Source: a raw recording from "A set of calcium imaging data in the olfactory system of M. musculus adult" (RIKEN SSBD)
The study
Two-photon GCaMP imaging in living adult mice, of sensory neurons, their axon terminals in glomeruli, and mitral/tufted cells. The collection compares activity during nasal airflow (natural breathing, artificial sniffing or continuous flow) and during odors at several dilutions.

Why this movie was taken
It is one odor trial among many. A tracheotomized mouse on artificial sniffing (one cycle per 0.6 s, inferred) received butyric acid 1:100 (inferred from the label) for 12 s. Stimulus times are not recorded; onset near 55 s is inferred from sampled trials of the series, so offset would be near 67 s. GCaMP3 is in mitral/tufted cells, probably dendrites in glomeruli (inferred). Both panels show the same 453 x 24 µm strip, 0.66 µm per pixel. Top: fluorescence, brighter with more calcium. Bottom: blurred dF/F against the 48-53 s mean; black no change, red +30%, yellow +80%, white +150% or more, blue -25%, cyan -50%. 272 frames, 0.103 s apart (each three scans averaged), 48.0-75.8 s of an 81 s recording. Motion and bleaching are uncorrected; detector offset is not subtracted.

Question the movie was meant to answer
Does mitral/tufted calcium signal change around odor exposure and with the sniff cycle, and if so where, when and in which direction?

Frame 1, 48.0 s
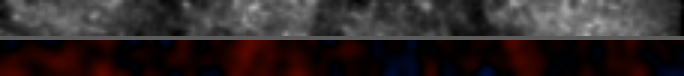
Mitral and tufted cells, the output neurons of the olfactory bulb, are idling before the odor, with resting calcium in what are probably their dendritic tufts. Each tuft normally sits in a single glomerulus, where axons of sensory neurons sharing one receptor type release glutamate onto it, while periglomerular, short-axon and granule cells inhibit the output neurons. Calcium entering through voltage-gated channels and NMDA receptors binds GCaMP3, so fluorescence follows depolarization and spiking with a lag of some hundred milliseconds. The strip crosses several brighter, mottled territories separated by dimmer gaps, consistent with neighbouring glomeruli and the cell-poor or unlabelled tissue between them, though resting brightness also depends on expression level.

Because the animal breathes through a tracheotomy, nasal airflow comes only from the pump. Other work shows that airflow alone can excite sensory neurons mechanically, so a sniff rhythm could exist without odor. Butyric acid will test whether these cells are excited, suppressed or re-timed.

At this moment dF/F shows only weak patches, mostly modest increases within the brighter territories and a few slight decreases elsewhere. These could reflect sniff-driven or spontaneous activity, but noise or slight tissue movement could produce the same pattern, and one frame cannot reveal a sniff phase.

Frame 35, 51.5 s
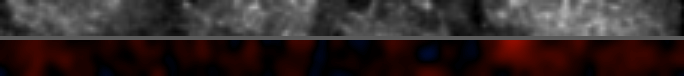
The output neurons are still in their pre-odor state, yet their calcium already pulses at the pump rate. It rises and falls six times by 51.5 s, with peaks near 48.4, 49.0, 49.7, 50.3, 50.9 and 51.5 s, a period of 0.60 s. The end territory opposite the brightest swings by about 6% either side of its mean, the brightest by about 5%, the two middle ones by about 4%, and the dim region beside the first by only about 2%. All run nearly in step, with at most a few hundredths of a second between them, although single cycles differ in size between territories.

Pump airflow is the likely driver. The respiratory rhythm of the bulb is thought to arise mainly from sensory neurons sensing air pressure [PMC8007577], and their glutamate would depolarize the tufts at each inhalation, with calcium clearing before the next. The unequal amplitudes probably reflect unequal airflow sensitivity between receptor types, with sister cells in each glomerulus kept together by shared input and gap junctions. The tissue stays still sideways to within about 0.1 µm throughout, so lateral motion does not produce the rhythm, though a small depth movement locked to the pump is harder to exclude. An odor response must exceed these swings.

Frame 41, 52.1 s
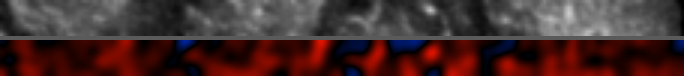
Output-neuron calcium runs through one more cycle of the pump-paced rhythm, and then the tissue itself moves. The signal is slightly raised at 51.5 s, below baseline nearly everywhere at 51.7-51.8 s, near baseline at 51.9 s, then positive in both end territories and the second at 52.0 s, while the dimmer third territory lags. This repeats the earlier cycles in timing and size, as expected if sensory neurons excite the tufts during each inhalation and calcium clears before the next. The tissue does not shift sideways during this fall and recovery, so lateral motion does not explain it.

The stronger signal at 52.1 s is different. Fine structures have been displaced by somewhat less than 1 µm, and paired rises and falls flank their edges, so that part of the increase is at least partly motion rather than calcium entry. A small movement of the animal is a likely cause, since no such shift accompanied the previous sniffs.

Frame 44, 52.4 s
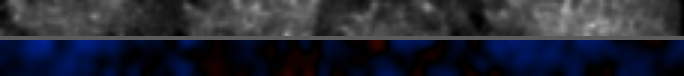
The output neurons' calcium signal falls again, about 0.6 s after the previous dip, keeping the pump's time through a tissue movement. The end territory opposite the brightest one starts to drop by 52.2 s, the brightest is mostly below baseline by 52.3 s, and both are broadly low at 52.4 s, while the second territory stays near baseline. If pump airflow drives the tufts, this is the phase when sensory input wanes, local inhibition may add to the fall, and calcium is cleared. The uneven depth of the fall would then reflect unequal airflow sensitivity between glomeruli, which is a guess.

The tissue is displaced furthest at 52.2 s, by just over 1 µm, and is almost back in place by 52.4 s, where the paired rises and falls along fine structures fade. Because the end territories dim while that displacement still holds, sideways motion alone does not explain the fall. The rhythm also ran through earlier cycles without such movement, so this shift is an interruption of it and not its source.

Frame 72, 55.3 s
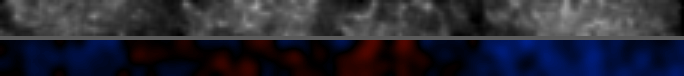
The output neurons keep pulsing with the pump, and no clear odor response has emerged by 55.3 s, around the inferred onset. Their calcium peaks near 52.6-52.7, 53.2, 53.9, 54.5 and 55.1 s, with troughs between, so the pre-odor rhythm continues at about 0.6 s. The glomeruli stay nearly in step in time but differ in the size of single pulses. The end territory opposite the brightest one reaches about +11% at 54.5 s while the third hardly rises; at 55.1 s the third gains about +7% and the brightest almost nothing.

Glomeruli probably differ in airflow drive, and release of glutamate or local inhibition may vary from sniff to sniff. Such uneven pulses make one uniform depth shift a poor explanation, though tilting tissue could still contribute, and sideways the tissue barely moves. At 55.3 s the two middle territories are patchily positive while both ends lie about 4-7% below baseline. Those low ends are no deeper than earlier sniff troughs, so odor-evoked suppression cannot be claimed yet.

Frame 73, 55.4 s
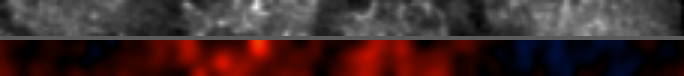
Output neurons in the two middle glomeruli begin to depolarize strongly, probably the first to feel butyric acid on a new inhalation. Within about 0.1 s, the patchy positives in the second and third territories grow into broad rises, about +13% on average, around +20% in the stronger parts and nearly +40% at a bright spot in the second. That exceeds the sniff pulses described earlier. The brightest territory is still just below baseline, and the opposite end only recovers to about baseline or just above.

If odor is arriving, sensory neurons feeding the middle glomeruli probably carry receptors that bind butyric acid well, and their glutamate would drive calcium into the tufts first. The ends may simply be slower or less sensitive, so inhibition need not be invoked to explain their delay.

Both ends also move upward, as the upstroke of the regular sniff pulse is due about now, so airflow contributes. Fine structures in the second territory brighten almost in place, which argues against sideways motion. One frame cannot show whether this persists, and odor onset is inferred.

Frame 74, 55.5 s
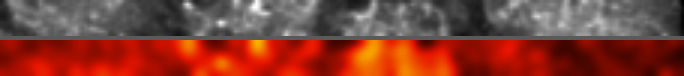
The output neurons' calcium rise has now spread to every glomerulus in the strip, strongest in the middle two, as expected if a butyric acid response is building within one inhalation. Within 0.1 s the second and third territories climb from about +20-40% to roughly +50-70% in their strongest parts, with the third now more broadly active than the second. The end territory opposite the brightest one reaches about +20-30%. The brightest swings from slightly below baseline to modestly positive, most on the side facing the third.

Its later, weaker rise could reflect lower-affinity receptors, slower recruitment, or airflow drive shared by all glomeruli. The gaps also rise, probably from out-of-focus dendrites and map blurring, though a depth shift could add a common component. Fine processes in the middle territories brighten largely in place, and the unequal amplitudes favour real calcium entry there. Persistence over coming sniffs remains the key test.

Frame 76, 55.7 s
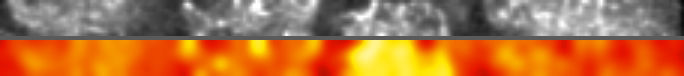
Output neurons throughout the strip keep gaining calcium, a widespread but graded response. Tufts in the third territory lead, climbing from about +50-60% to roughly +80-110% over 0.2 s. The second reaches about +80% only at its bright spots, one of which has already levelled off. The two ends catch up to about +40-60%, well above their pre-odor sniff pulses.

The steps are mostly larger before 55.6 s than after it, as if the glutamate release of this first odor-bearing inhalation were waning or feedback inhibition were beginning to limit calcium entry. GCaMP3's lag makes that timing approximate.

The third glomerulus probably receives the strongest butyric acid input, while at 1:100 lower-affinity receptors could recruit the others. Fine processes brighten in place, making motion an unlikely main cause, although out-of-focus signal probably contributes to the rising gaps. Airflow alone gave pulses of only a few percent here before, so most of this rise needs another drive, and odor is the obvious one.

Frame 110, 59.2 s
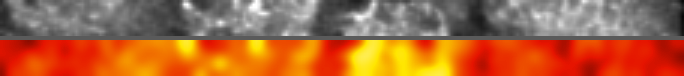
Output neurons gain still more calcium over the second odor sniff, then the response declines unequally, carrying a pulse with every pump cycle while odor is probably still present. After a brief pause near 55.9 s, tufts in the third glomerulus reach about +100-135% by 56.2-56.3 s, and the others roughly +50-90%. Later pulses peak near 56.8, 57.4, 58.1, 58.7 and 59.3 s, each followed by a partial fall. Calcium and slow GCaMP3 signals from successive inhalations therefore sum, so that a large tonic rise carries the rhythm.

The response lasts many sniffs and its pulses in the third swing far more than before odor, favouring odor over ordinary airflow drive. From 56.3 to 59.3 s the successive peaks shrink by nearly half at both ends, to about +40%, while the third still peaks above +70%. The first territory's dim side facing the second fades least, perhaps because it contains different tufts.

Adaptation of the sensory neurons is one likely cause. In other anesthetized mice, habituation after prolonged odor was traced mainly to reduced peripheral input, with the axon terminals still able to release glutamate [PMC4585128]. Local inhibition could add to it. Uniform bleaching or a shared depth shift fits this unequal decline poorly.

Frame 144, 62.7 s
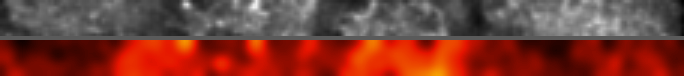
Output neurons in every glomerulus are gradually losing calcium, sniff by sniff, although the odor is probably still flowing until about 67 s. In the third glomerulus the mean pulse peaks sink from about +73% at 59.3 s to +58% at 62.3 s, and the troughs from about +55% to +37%. At 62.7 s, close to a trough, the second lies at about +15-30% outside its bright spots and both ends at about +5-20%, but the ends still climb to +25-30% with each inhalation. The loss is steady, with no sudden steps beyond the pulses themselves.

Adaptation of sensory neurons, or presynaptic inhibition of their terminals, could weaken glutamate drive everywhere. Bleaching or a slow depth shift may add to the fall. The rhythm has also been re-timed slightly. The brightest territory now peaks about 0.05 s after the third, averaged over many cycles, whereas before odor they peaked almost together. Odor may therefore add drive that reaches its glomerulus later in the cycle.

The dim region between the first and second territories keeps about +30-40% beside a neighbour near +13%, with a sharp border. This strengthens the guess that it contains different tufts, perhaps of a separate, poorly labelled or out-of-focus glomerulus.

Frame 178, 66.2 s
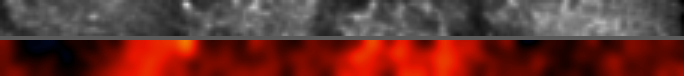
Output neurons keep losing calcium slowly while odor is probably still present, and the response narrows to two places on which the sniff rhythm still rides. In the third glomerulus the mean pulse peaks fall from about +57% near 63.5-64.1 s to +46% at 65.9 s, and the troughs from about +34% to +27%, so each inhalation still adds roughly 20%. The dim region between the first and second holds about +30-35% with much smaller pulses. Sensory drive there probably adapts toward a lower steady level rather than failing completely.

Most of the second territory swings between about +15% and +30%. Its interior bright spot fades from pulses of about +55% at 63.6 s to about +30% at 65.9 s, whereas the spot bordering the dim region, after a shallow dip near 65.0 s, still reaches about +50%. That spot may therefore belong to the dim region's tufts, a guess that would also explain their shared persistence.

Both ends approach baseline in their troughs. Part of the first dips slightly below it from 63.8 s, but only between inhalations and by no more than about 5%, so these are sniff troughs on a fading response and not lasting inhibition.

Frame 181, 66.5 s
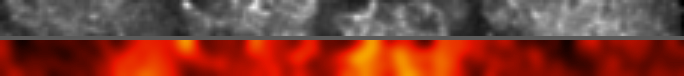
Output neurons show their next calcium pulse within one sniff, strongest in the glomeruli that responded best to the odor. Little rises at 66.3 s, and part of the first territory dips slightly below baseline. Then, within 0.2 s, tufts in the third glomerulus climb from about +20-40% to +30-60%, and the second from about +10-20% to +20-35%. Both ends gain only modestly.

Probably the next inhalation delivers butyric acid to sensory neurons that still respond, and their glutamate drives calcium into the tufts again. The second territory's interior spot rebounds to about +40%, so it has not lost its drive.

The dim region rises only from about +30% to +35%, and its bordering spot from about +45% to +53%, suggesting more tonic or out-of-focus activity in the dim region. Processes in the middle territories brighten mostly in place. That, the unequal gains and the lack of any sideways shift favour calcium entry, though a small depth movement could contribute.

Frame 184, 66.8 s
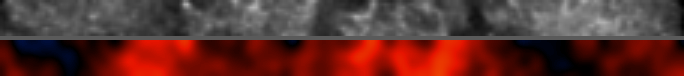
Output neurons lose most of the latest calcium rise within about 0.3 s, completing another sniff-locked pulse while odor is probably still present. The pattern barely changes by 66.6 s, then drops in two steps to 66.8 s. Tufts in the third glomerulus fall from about +30-60% to +20-35%, and most of the second to about +10%. Both ends return to near baseline, with small patches slightly below it.

Sensory glutamate release probably wanes between inhalations, perhaps helped by local inhibition, as calcium is cleared. Rising and falling within roughly 0.5-0.6 s, this pulse repeats those seen throughout the odor period, a sniff rhythm riding on the remaining response.

The dim region eases to about +27%, but its bordering spot drops from about +54% to +31%, so the spot follows the sniffs more closely than the dim region itself. Relative to each territory's brightness the losses elsewhere are similar, but no sideways movement accompanies them, and in the third the swing is about three times its pre-odor size with the same pump. A shared depth shift is therefore a poor main cause. The slight negative patches are too small to claim inhibition, and the inferred odor offset is still just ahead.

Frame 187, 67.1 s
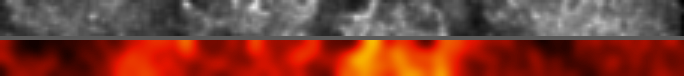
Output neurons take up calcium in another pulse, about 0.6 s after the last rise and so one sniff later, continuing the sniff rhythm on top of the fading odor response. Little changes by 66.9 s apart from a bright spot inside the second territory. By 67.0 s most territories step up together, then gain only slightly. Tufts in the third glomerulus climb from about +20-35% to +30-60%, most toward the second, which rises from about +10% to +20-30%. The ends move from near or just below baseline to about +5-20%, so those small deficits were probably sniff troughs rather than lasting inhibition.

The best-driven glomeruli again gain most, as expected if each inhalation renews sensory glutamate release. The dim region rises less, to about +30-35%. Processes brighten mostly in place, without measurable sideways shift. In the third glomerulus this pulse rises by nearly 20%, against swings of some 8% from airflow alone before the odor, so butyric acid is probably still reaching the nose at this inhalation although its offset is inferred near now.

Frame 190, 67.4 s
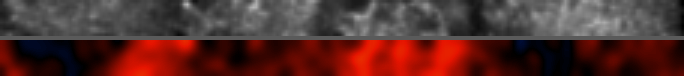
Output neurons lose calcium again over about 0.3 s, as expected in the trough after a sniff-driven pulse. The decline starts modestly at 67.2 s and deepens through 67.4 s. Tufts in the third glomerulus fall from about +30-60% to a mean of +26%, and most of the second from about +20-30% to roughly +5-15%. Both ends return to near baseline, with patches just below it first in the first territory, then in the brightest.

This low comes about 0.6 s after the one at 66.8 s, in time with the preceding sniffs. Sensory glutamate release probably pauses between inhalations while calcium is cleared. The second territory ends slightly lower than in that trough, which could mean odor is leaving, but one cycle cannot separate offset from continued adaptation.

The dim region only eases to about +25%, a smaller loss even relative to its brightness. Together with processes dimming mostly in place, this makes a uniform depth shift less likely, though out-of-focus signal could dilute its pulse.

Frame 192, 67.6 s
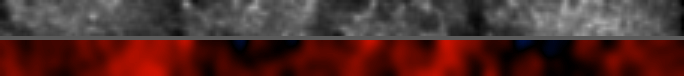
Output neurons in the third glomerulus keep losing calcium just when the next sniff pulse is expected, as they would if butyric acid were now leaving the nose. Their tufts fall from about +30-40% to roughly +10-30% by 67.6 s, most steeply in the first 0.1 s and below both earlier troughs. The preceding pulses stepped up near 66.4 and 67.0 s, so another was due about now.

The first territory instead recovers from slightly below baseline to about +5-15%. Airflow alone may still drive it weakly, while the third glomerulus loses the odor-dependent part of its glutamate input. That is a guess, and a pulse delayed by one frame would look the same.

The second territory stays near 0-15%, the brightest near baseline with small deficits, and the dim region eases to about +20-25%. Fine processes remain in place and the territories move in opposite directions, so sideways motion or a uniform depth shift explains this poorly. Continued adaptation remains possible until the next sniff is seen.

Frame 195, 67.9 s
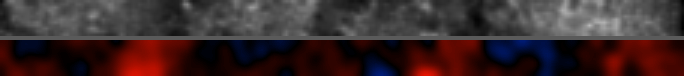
Output neurons in the third glomerulus miss their expected sniff pulse, which fits butyric acid leaving the nose. Instead of stepping up, most of their tufts sink from about +10-30% toward baseline by 67.9 s, with one patch slightly below it. A pulse delayed by one frame, which I left open, now looks unlikely.

The second territory and the brightest do recover slightly at 67.7 s, while the first holds near +10-15% until 67.8 s. All three then decline, with small deficits by 67.9 s, clearest on the brightest territory's side facing the third. This weak rise and fall roughly keeps the earlier timing, so airflow may still excite these tufts modestly after odor-driven glutamate release fades.

The deficits could reflect a sniff trough or lingering local inhibition, but bleaching or slight tissue movement could produce them too. The dim region keeps about +20-30%, perhaps because its calcium clears more slowly or its sensory drive outlasts the odor.

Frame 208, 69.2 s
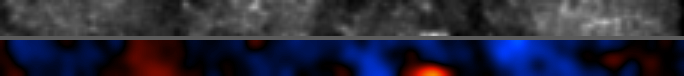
Output neurons now separate into two behaviors after the inferred odor offset: some keep pulsing with the pump, while others stop pulsing and sink below their pre-odor calcium. Tufts in the first territory rise to about +10% at 68.3 s, fall by 68.6 s, rise again at 68.8 s, then drop slightly below baseline by 69.2 s. The second and a bright spot inside it pulse in step. This 0.6 s spacing, close to the pre-odor rhythm, supports airflow still exciting these tufts without odor.

The third territory, which responded most strongly, shows almost no pulse although the pump is presumably still running. Its side facing the second deepens to about -13%, and the brightest territory's side facing the third to about -15 to -25%, with only small recoveries between troughs. Sensory neurons adapted by the odor may have lost their airflow drive as well; lingering inhibition or an afterhyperpolarization could also do this. Uniform bleaching would not remove a rhythm, and the rest of the brightest territory stays near baseline.

A structure at the third territory's imaged border climbs from about +30% to +55-60%, irregularly and without following the sniffs. The tissue does not move sideways meanwhile, so a prolonged calcium rise in one dendrite or cell is more likely than drift into view.

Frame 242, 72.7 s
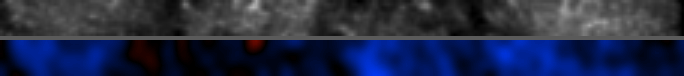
Output neurons settle into a broader, modest calcium deficit several seconds after the inferred odor offset, and pump-paced pulses persist in some glomeruli only. The first territory swings every 0.6 s from about -10% to near baseline, and the second by about 4% around a level near baseline, much as before odor. The brightest pulses more weakly. The third hardly pulses at all, less than a quarter of its pre-odor swing; its side facing the second stays near -15%, and by 71.6 s most of the territory lies below baseline. The deficit extends across more of the brightest territory, though its deepest patch eases slightly. The dim region fades from about +10% to near baseline.

Reduced drive from sensory neurons still recovering after odor would explain both the lost pulses and the lower calcium of the third. Other work found that suppressed mitral and tufted calcium is nearly always matched by reduced glutamate input [PMC8059884], which favours this over local inhibition alone. Gradual bleaching or depth drift could add to the deficit, so its size is uncertain.

The border structure at the third territory's edge dims from about +55-60% to near baseline by 71.6 s, while nearby processes stay in place, which fits the end of a slow calcium transient.

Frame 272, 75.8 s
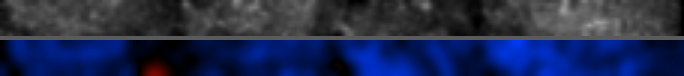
Output neurons end the sequence mostly below their pre-odor calcium level, but several glomeruli still follow the pump. The first territory swings between about -12% and near baseline every 0.6 s to the last frame, for example low at 73.3 s, up at 73.6 s and low again at 74.0 s. The second pulses more weakly while its mean slides to about -5%, and the pulses of its interior spot shrink with it. Airflow therefore probably still excites these tufts each inhalation without odor.

The third territory barely joins in, and its side facing the second stays near -15 to -17%. Its sensory neurons or their targets have not regained the airflow response seen before odor, some eight seconds after the inferred offset. Adaptation of receptor neurons, which would dull odor and airflow drive together, is one explanation, and lasting inhibition another; bleaching can lower the level but not erase the rhythm. The dim region fades to near baseline except for one patch, so its long tail has mostly cleared.

Overall, the odor period brought graded excitation, strongest in the third glomerulus, carrying sniff pulses throughout. Afterward that glomerulus lost its pulses, while the depth of the calcium deficit remains uncertain.

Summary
Mitral and tufted cells receive glutamate from sensory axons within glomeruli, while local interneurons restrain them; GCaMP3 reports the resulting calcium with a lag. Before odor (48-55 s), calcium in their probable dendritic tufts pulsed every 0.60 s, the pump period, by about 4-6% either side of baseline and nearly in step along the strip; a brief tissue shift of just over 1 µm interrupted this at 52.1-52.3 s. From 55.4 s, near the inferred onset, calcium rose first in the two middle territories, then everywhere by 55.5 s. Mean signal peaked at 56.2-56.3 s, about +110% in the third territory and roughly +65-75% elsewhere. It then declined unequally while odor was probably still present, as adaptation or inhibition would predict, with a pulse at every sniff. By 66.2 s the response persisted mainly in the third territory and the dim region between the first and second. After a last pulse at 67.1 s the third territory fell and stopped pulsing, while the first and second kept a rhythm of 4-5%. By 75.8 s most territories lay modestly below baseline.

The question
The movie answers most of it. Excitation around odor exposure is clear: calcium rises in every territory, strongest in the third, lasts about 12 s and fades unequally. Three repeat trials of the same strip show the same order and time course, which chance motion cannot explain, though without a blank or another odor the response cannot be called specific to butyric acid. Sniff modulation is also clear: a 0.60 s rhythm runs before, during and after odor, and sideways tissue movement locked to it is negligible. The third territory's swing grows from about 4% to 11% with odor, then falls below 1%, whereas the first changes little, so a pump-locked depth movement shared by all cannot be the main cause. Airflow was not recorded, so the link to inhalation is inferred. Suppression is partly supported. The third loses its pulses after odor in all four trials, but the accompanying deficits of about -10 to -25% (68-76 s) could include bleaching or drift.

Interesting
1. The third territory responded most to odor and then lost the airflow pulses it had shown before, for at least eight seconds, while the first and second kept theirs. Sensory neurons may adapt so that odor and airflow drive fail together; in other mice habituation was traced mainly to peripheral input [PMC4585128]. Lingering inhibition is the alternative. Sure of the loss, which repeats in all four trials; unsure of the cause. Imaging sensory terminals under airflow alone after odors of different length, and local GABA-receptor block, would separate them.

2. During odor the brightest territory peaked about 0.05 s after the third within each sniff, having peaked nearly with it before odor. The shift appears in all four trials but is shorter than one frame, so it rests on averaging many cycles. Odor may re-time as well as excite these cells. Faster imaging with recorded airflow, several odors and several concentrations would test it.

3. The dim region between the first and second territories held about +30% late in the odor period, pulsed weakly and outlasted the third territory's response. It may contain another glomerulus or more tonically driven cells; out-of-focus signal is possible. Moderately sure of the difference, unsure of the cause. Z-stacks, cell-type-specific GCaMP and imaging of sensory terminals would test it.

